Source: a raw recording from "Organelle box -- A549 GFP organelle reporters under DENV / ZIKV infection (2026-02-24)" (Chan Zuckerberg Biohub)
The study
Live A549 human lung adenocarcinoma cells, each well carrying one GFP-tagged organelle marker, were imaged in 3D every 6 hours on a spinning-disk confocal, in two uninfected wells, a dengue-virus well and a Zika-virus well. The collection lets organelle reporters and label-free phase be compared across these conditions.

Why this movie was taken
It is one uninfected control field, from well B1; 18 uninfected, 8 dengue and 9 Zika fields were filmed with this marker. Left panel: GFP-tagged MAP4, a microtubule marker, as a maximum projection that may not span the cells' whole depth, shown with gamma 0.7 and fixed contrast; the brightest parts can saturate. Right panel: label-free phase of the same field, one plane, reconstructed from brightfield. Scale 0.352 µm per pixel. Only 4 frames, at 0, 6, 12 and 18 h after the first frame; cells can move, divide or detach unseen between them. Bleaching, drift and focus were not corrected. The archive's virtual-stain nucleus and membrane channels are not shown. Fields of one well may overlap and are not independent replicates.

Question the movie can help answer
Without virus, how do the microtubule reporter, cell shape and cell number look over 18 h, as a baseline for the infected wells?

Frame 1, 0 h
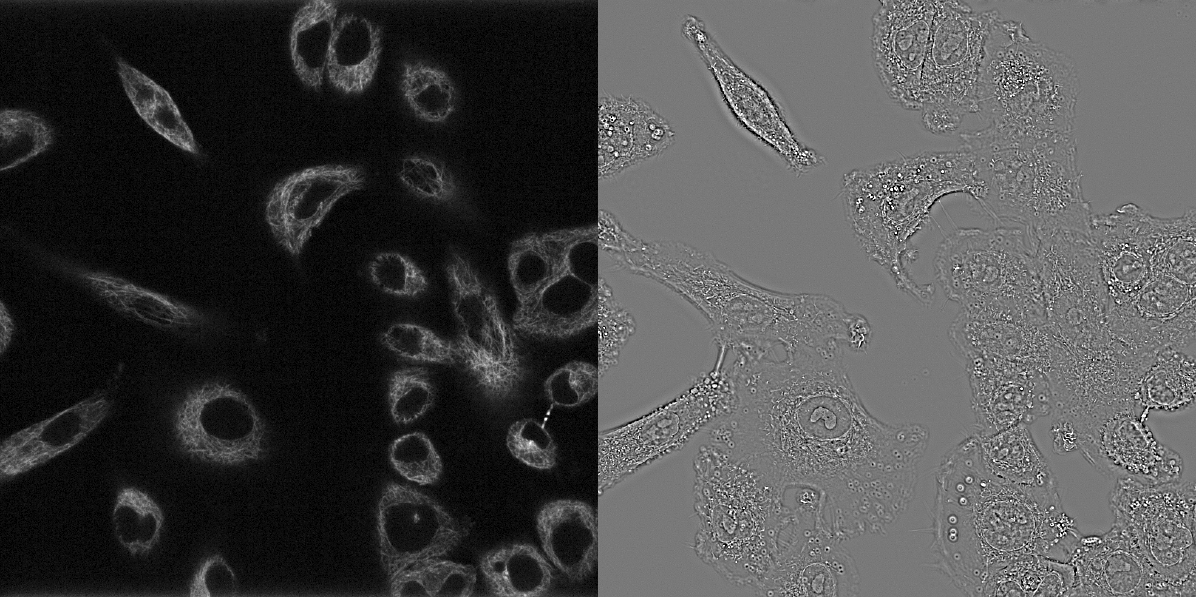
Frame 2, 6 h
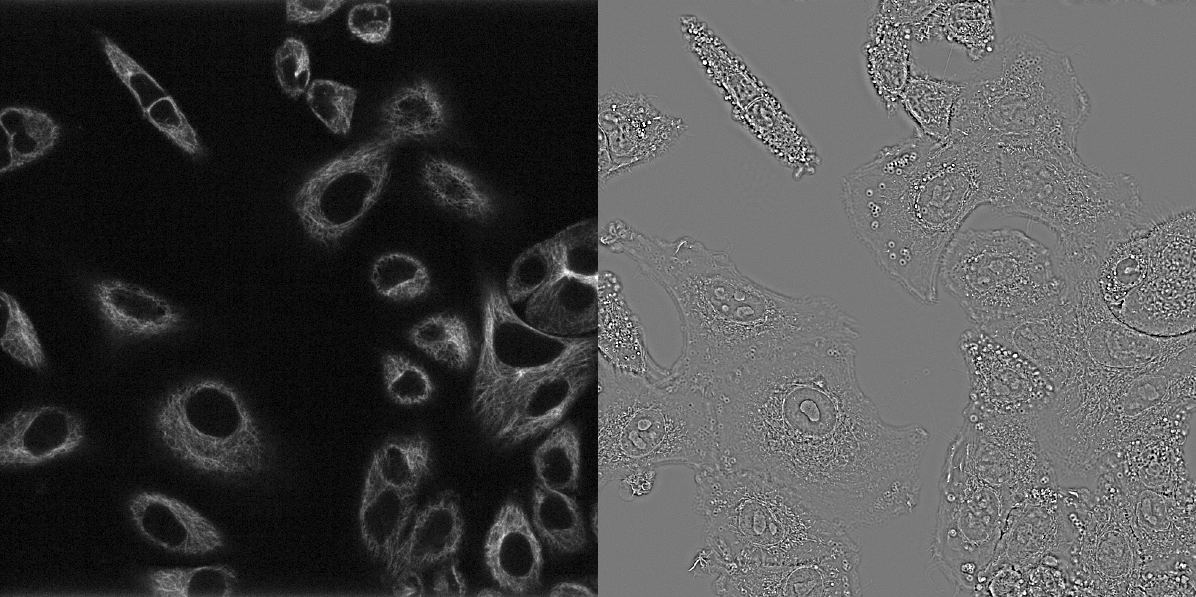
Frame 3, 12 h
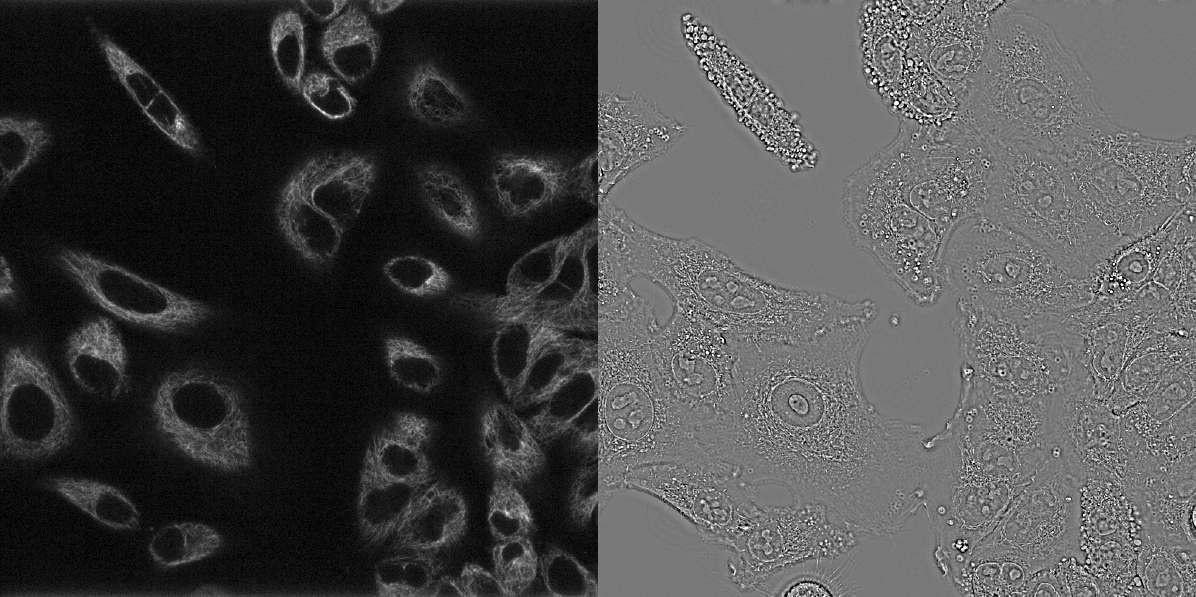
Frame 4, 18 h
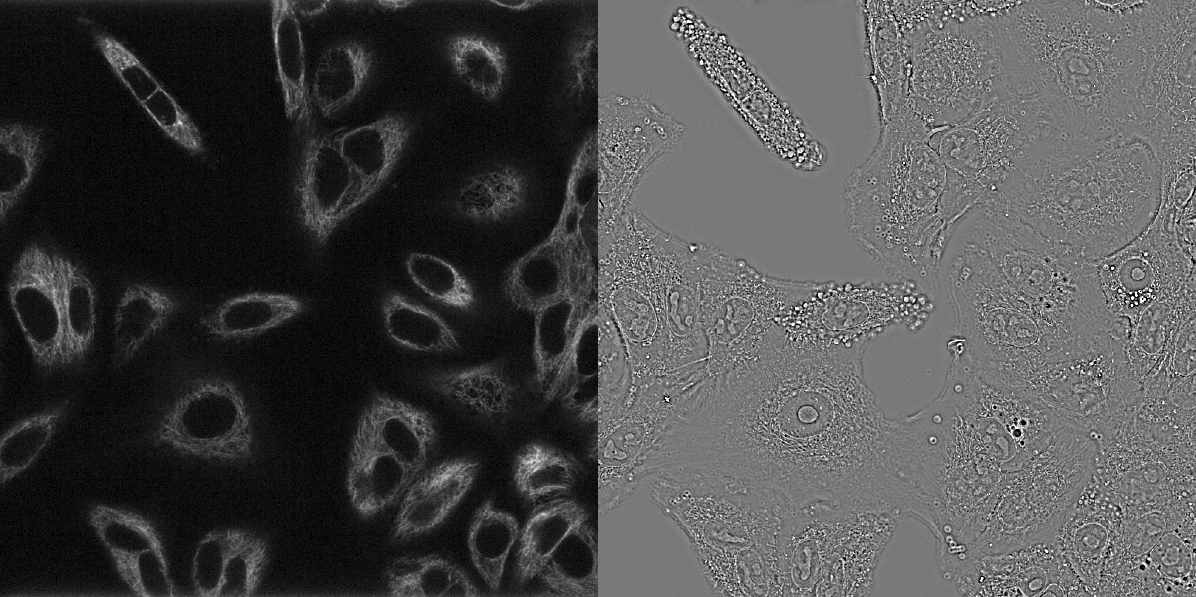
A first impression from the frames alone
Single nucleolus changes from curved to bean-shaped to oval to round over 18 h in a cell that never divides. Seen: in phase, this interphase nucleus keeps one large nucleolar body that becomes compact and finally round and central. The cell stays very spread while many neighbours divide. Established: fused nucleoli relax toward spheres like liquid droplets, and reduced rRNA synthesis can also round them. Inference: either a slow fusion or relaxation is being caught, or the cell has left the cycle (polyploid or senescent) and ribosome production is falling. It matters as a baseline, because nucleolar rounding in infected wells could be mistaken for a viral effect.

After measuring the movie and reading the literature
A curved nucleolus rounds up over 18 hours
In one uninfected lung cancer cell, seen with a single nucleus at all four time points, the one visible nucleolus (the cell's ribosome factory) went from a curved sausage to a near-ball over 18 hours; this looks like a slow liquid drop rounding up, but the cause was not tested.

The cause cannot be established here: the z-stack, faster imaging and nucleolar or cell-cycle markers are missing. What is seen is solid for one cell. A large, flat A549 cell, with one nucleus at all four time points, carries one visible nucleolus that is a bent sausage at 0 h, a bean at 6 h, an oval at 12 h and nearly round at 18 h. Circularity rises from 0.60 to 0.90 and solidity from 0.85 to 0.985, whatever the smoothing.

The body shortens from 11.0 to 7.7 µm as its mean width grows from 3.9 to 6.2 µm. If its cross-section is round, volume is kept or rises by 7 to 20% depending on where the edge is drawn. If it is a slab of fixed thickness, volume falls 24% with the area. One phase plane cannot choose between these. A round rod turned end-on would look 4 µm wide, not 7 µm, and the nucleus keeps its aspect ratio, so simple rotation is unlikely; slight softness at 0 h does not explain a resolved concave rim.

The favoured reading is slow rounding of a liquid-like body, perhaps after a fusion nobody saw. Human nucleoli are known to fuse through interphase and to round over hours. Several results count against simple relaxation. Published constants predict about 0.9 h for a drop of this size, far faster than seen; aspect ratio rises slightly at 6 h and then falls faster late than early; and projected area shrinks. Chromatin hindrance or a gradual change of cell state would have to be added.

Nor is it general. Of 6 cells followed for at least two frames, this is the 1 clear case and 1 more is weak: the second cell's measured change depended on settings, so I withdraw it as a measured repeat. One cell went the opposite way, and three kept several or elongated nucleoli while legible. The other five movies gave no tracked match, and the template census cannot give a rate or compare virus with control.

The first reader's alternatives, cell-cycle exit or falling ribosome production, remain untested. The nucleus is about twice the median projected area, which fits polyploidy, senescence or flattening alike. Acute drug-like stress acts within an hour; a gradual decline is not excluded.

The record mentions no nucleoli. The process is already in print; what is left is one label-free A549 example, and a caution that a round nucleolus can arise in an uninfected well.

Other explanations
1) Change of cell state (cell-cycle exit, senescence, lost Ki-67 or chromatin tethering) permitting the rounding: about 35% as a contributing cause, may coexist with the main one. For: spread cell, nucleus about twice median area, the slow pace; Ki-67 loss rounds nucleoli. Against: no marker; not dividing in 18 h is ordinary. 2) Falling rRNA synthesis or nucleolar stress: about 15%. For: rounding plus 24% less projected area, which is a true loss if thickness was constant. Against: CX-5461 acts within an hour; a gradual decline is not excluded. 3) Rotation or end-on view of an unchanged body: about 6%. A round rod 3.9 µm wide should look about 4 µm across, not 7 µm; a curved plate could evade this. 4) Focus or plane change producing the shape series: about 5%; 0 h is slightly softer, yet its concave rim is resolved. 5) Wrong cell: under 2%. 6) More nucleoli outside the plane: about 15%, would undo 'single', not the shape change.

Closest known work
Nearest opened: PMC6879204 (passages): HeLa nucleoli fuse through interphase and round over hours, area about conserved. Same kind of rounding; differs in fluorescence, hours rather than 18 h, and seen fusion. Left as new: only one label-free A549 example over 18 h. Others: PMC13144362 (passages): Ki-67 depletion rounds nucleoli, time-lapse up to 22 h; induced. PMC9385865 (passages): CX-5461 makes compact spherical nucleoli within an hour with area loss; drug-induced. PMC11018602 (passages): arrest remodels nucleolar substructure; single round nucleolus in adipogenesis or after actin disruption; stem cells, fixed. PMC12748510 (passages): senescent cells have fewer, larger nucleoli. PMC8613291 (not opened, abstract): simulated chromatin retards coalescence. PMC5709411 (not opened, abstract): Zika disrupts nucleoli in neural cells.

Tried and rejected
Withdrawn: the second main-field cell as a measured repeat. Its 12 h aspect ratio is 1.55 with my first settings but 1.19-1.20 with a narrower search ring, and the outline leaks to 54-59 µm² at sigma 4 with the wider rings; its 18 h value runs 1.09-1.30. By eye it goes from lobed at 0-6 h to compact at 12-18 h, with a mitotic cell overlapping at 6 h, so it is the weak case. Corrected: my earlier statement that published constants predict hours; they give about 0.9 h. The six cells: target (clear); second cell (weak); uninfected1_5 lipid-rich cell (opposite); elongated neighbour, several irregular nucleoli at 0-12 h; main-field cell near x 1010, y 275, two bodies at 0-12 h; uninfected2_3 cell, elongated body at 0-6 h, then blurred. None was chosen at random. Threshold nucleolar outlines and the first nuclear segmentation failed and were replaced. Template census: 24 frames of 6 movies, 4 hits above 0.6: the template itself, the second cell, two nucleoli of multi-nucleolus nuclei; it also hit debris and missed cases, so it gives no rate or virus comparison.

